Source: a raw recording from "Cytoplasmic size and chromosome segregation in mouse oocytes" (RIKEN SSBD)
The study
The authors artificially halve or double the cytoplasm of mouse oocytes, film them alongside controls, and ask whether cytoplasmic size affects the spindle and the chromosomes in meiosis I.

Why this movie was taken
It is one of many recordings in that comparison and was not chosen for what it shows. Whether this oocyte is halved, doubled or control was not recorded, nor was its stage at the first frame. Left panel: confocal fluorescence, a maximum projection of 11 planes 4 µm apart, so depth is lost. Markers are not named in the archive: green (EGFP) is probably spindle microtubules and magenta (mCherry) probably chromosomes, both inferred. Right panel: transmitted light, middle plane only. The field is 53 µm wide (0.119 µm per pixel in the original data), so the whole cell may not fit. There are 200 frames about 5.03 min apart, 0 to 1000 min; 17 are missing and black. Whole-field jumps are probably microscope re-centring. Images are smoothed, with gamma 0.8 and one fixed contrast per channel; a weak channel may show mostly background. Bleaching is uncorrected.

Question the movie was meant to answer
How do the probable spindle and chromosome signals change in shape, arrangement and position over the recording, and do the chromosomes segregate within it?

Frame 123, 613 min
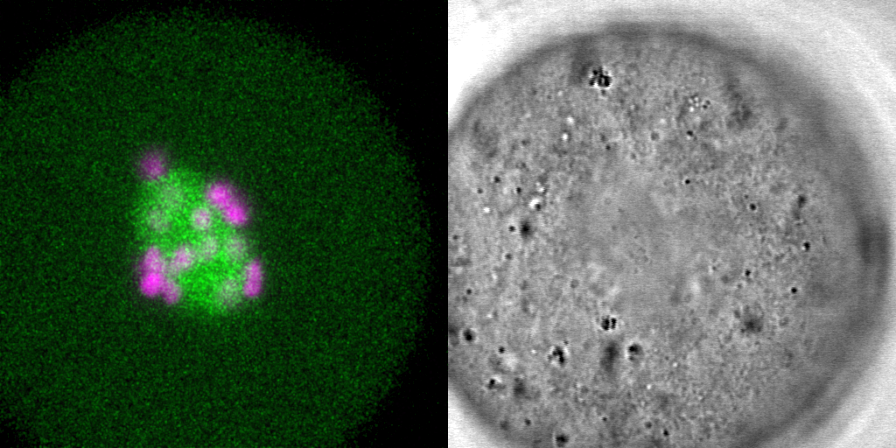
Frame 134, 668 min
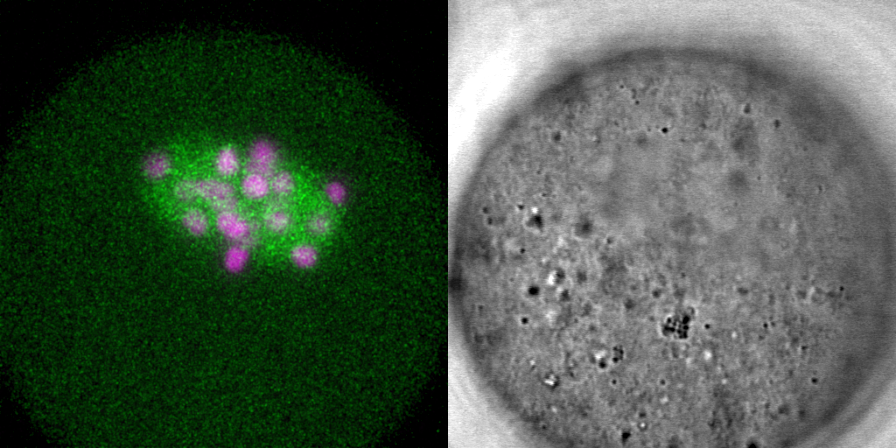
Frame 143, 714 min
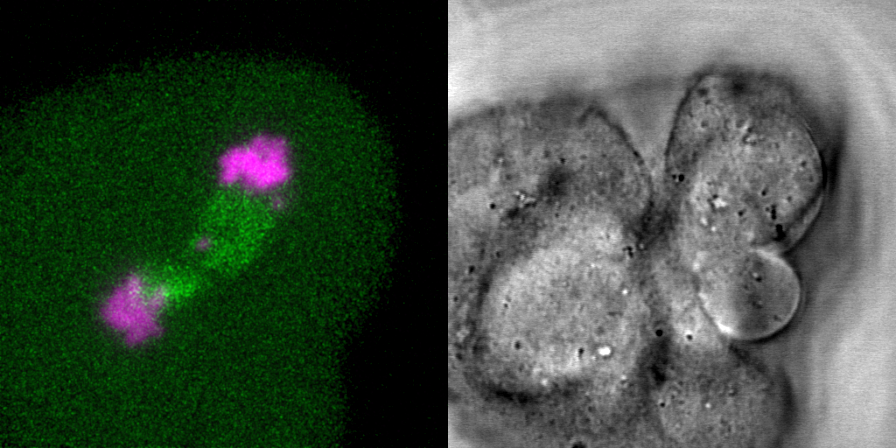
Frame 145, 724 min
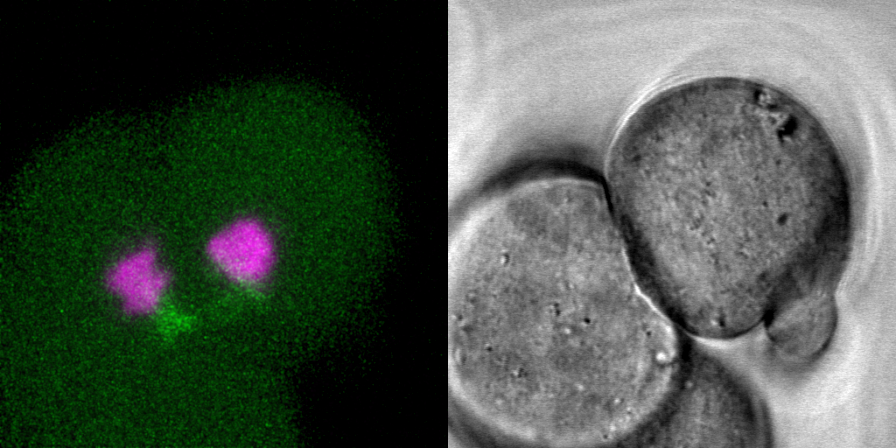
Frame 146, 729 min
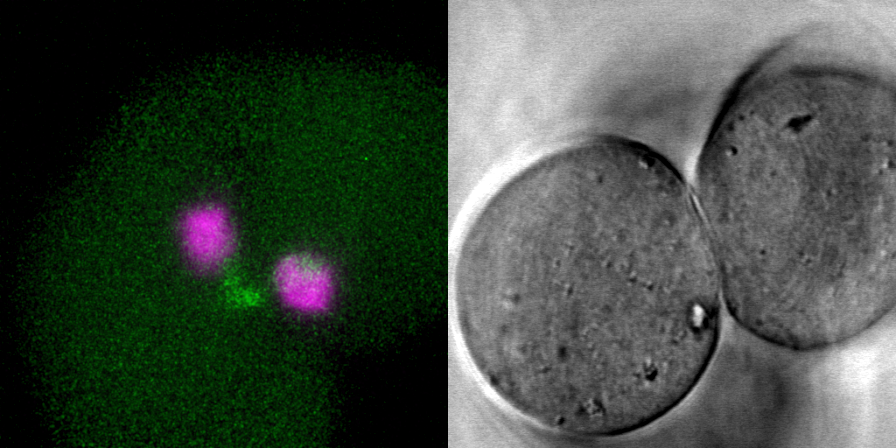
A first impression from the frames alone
Anaphase I begins with probable bivalents scattered along the whole spindle and no visible plate. Seen: from 613 to 693 min clumps lie along the full spindle, some at its ends. At 698 min two groups stand apart, and by 714 min they are compact. Known: the mouse oocyte checkpoint tolerates a few misaligned bivalents. Here alignment appears poor across much of the set, not just for one or two. Inference: checkpoint signalling was satisfied or worn down without congression, or a plate formed in the roughly 5-10 min before separation and was missed. Shrinkage and multiplication of clumps at 693 min could be early homologue parting.

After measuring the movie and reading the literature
One egg cell separates chromosomes before lining up
In one mouse egg cell of the four filmed here, the chromosome pairs began to separate while several still appeared to lie towards the ends of the spindle, and no line-up across the middle was seen in the frames before; the flat recording leaves some doubt, and no other film clearly repeats it.

Two tests that would decide this cannot be run: 3D positions of the chromosomes, because only a projection is available, and any attachment, checkpoint or securin signal, because none was filmed. A third, repetition, did not come out clearly: 0 of 3 other movies.

A mouse oocyte in meiosis I normally gathers 20 chromosome pairs at the middle of the spindle before parting them (established). In this oocyte the green structure elongated from about 613 min, and from 618 to 689 min 15-19 clumps were countable, 6-11 of them more than 3 µm from the middle clump along the axis. No plate is visible in any of those 14 frames. At 694 min more clumps appear at most detector settings, and at 699 min two groups stand 18.9 µm apart. Those observations of the first reader hold. The scatter was easing, though: at 684-689 min there was a loose central cluster with about 5-7 outliers.

Could projection have made this? Partly. In L32 a good plate came to look scattered as its spindle turned end-on, with its along/across spread rising to 1.26, and this oocyte's last frames, at 1.14-1.36, overlap that. But L32's spindle then looked nearly round, whereas here it stayed elongated (aspect 1.73-2.34), and its axis agreed with the direction in which the chromosomes parted. A simulated plate like L3's reaches 1.14 in about 2% of draws, a thick one in 9%. I put the projection rival at 20%. A plate lost between frames is unlikely because no frame is missing from 126 to 147.

L37, the only other oocyte that divides, looked at first like a repeat. It had an earlier belt of stretched chromosomes, and its spindle axis just before did not match the separation, so it may be a plate seen obliquely. I do not count it.

Seen, then: one oocyte parting its chromosomes from a projected scatter. Untested: why. Satisfied attachments, a worn-down checkpoint and poor health all fit.

The kind of event is known. The source abstract names anaphase entry with misaligned chromosomes (paper not readable), and HSET-overexpressing oocytes do it with little delay (PMC5797964). Other results point the other way: reduced Kif11 delays or blocks anaphase (PMC12457643). What might be new is only that this cell is small, 54.9 µm, possibly halved, but one unlabelled cell cannot show that. The treatment record and the original stacks would settle it.

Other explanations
1. Plate on a tilted spindle, or plate seen obliquely: about 20%, raised after checks. For: L32 shows it can happen; as its spindle turned end-on (aspect 1.39 to 1.07) a real plate came to look scattered and its ratio rose to 1.26; L37 may be another. Main-movie ratios at 132-138 (1.14-1.36) overlap this. Projected length drops from 25.4 to 22.3 µm, compatible with some tilt. Against: the high L32 ratios came at aspect 1.07-1.20, the main spindle is at 1.73-2.34, and the division axis agrees. In a simple simulation, 20 clumps in a plate like L3's (axial 1.7, radial 3.2 µm) give a ratio of 1.14 or more in 1.9% of draws; a thick plate (2.5 µm) in 9.3%. Those are single draws; consecutive frames are not independent, and a plate with an oval outline was not modelled.
2. Plate formed and missed between frames: under 5%. Frames 134-140 are all present at 5 min.
3. Slow anaphase already under way before 139: about 7%. Counts stay below 20 at the main setting until 139, but finer settings give 20-32, so this is not excluded.
4. Univalents or early-separated chromatids: about 5%; no centromere marker.
5. Unhealthy or light-damaged oocyte as a contributor to poor alignment: about 35%, not exclusive. The green structure stayed near round (aspect 1.01-1.14) in sampled frames 24-120, and no test of health exists.
6. Satisfied attachment against checkpoint decay: cannot be told apart.

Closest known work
PMC5797964 (opened at passages), the nearest opened: HSET-overexpressing mouse oocytes; 40% had chromosomes not aligned before anaphase, and anaphase came with only a modest delay. Same: anaphase I without full alignment on a normal-length spindle. Differs: overexpression, fast bipolarisation; unaligned chromosomes never seen in its controls.
PMC3898714 (opened at passages): abstract states that MI is unaffected by misaligned bivalents and cites Lane 2012, Gui and Homer 2012, Sebestova 2012 and Kolano 2012 (not opened). Same principle; its own subject is cohesin.
PMC7253481 (opened at passages): Ndc80-deleted oocytes enter aberrant anaphase without a stable bipolar spindle; Prc1 RNAi gives late bipolarisation and misalignment but delays anaphase. Differs by gene loss.
PMC12457643 (opened at passages): reduced Kif11 gives poor elongation, misalignment and delayed or blocked anaphase, an opposite outcome.
PMC7877541 (opened at passages): cites the source as showing faster anaphase in larger oocytes.
PMC12800424 (opened at passages): cites the source only.
PMC3220673 (abstract only): a single bivalent efficiently inhibits cyclin B1 destruction, which speaks against a generally weak checkpoint.
Left as new: at most the number of bivalents off the middle and the possible small cell size, in one cell.

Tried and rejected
Rejected on checking: L37 as a clear repeat; the argument that no tilt could ever give a ratio above 1, since L32's plate near end-on and simulated small samples both exceed it; the statement that the spindle became bipolar very late, since a near-round outline could also be a bipolar spindle seen end-on and only its outline was measured; neighbour direction as evidence for homologue parting at 139.
Other failures: first circle fits outlined the spindle and were redone; L32 gave no usable size and L37 fits after frame 36 were inconsistent; clump counts fall in tight plates because clumps merge, so L3 and L32 fractions rest on 11 merged peaks. Intensity spread does not depend on counting. Literature searches did not return the source paper.

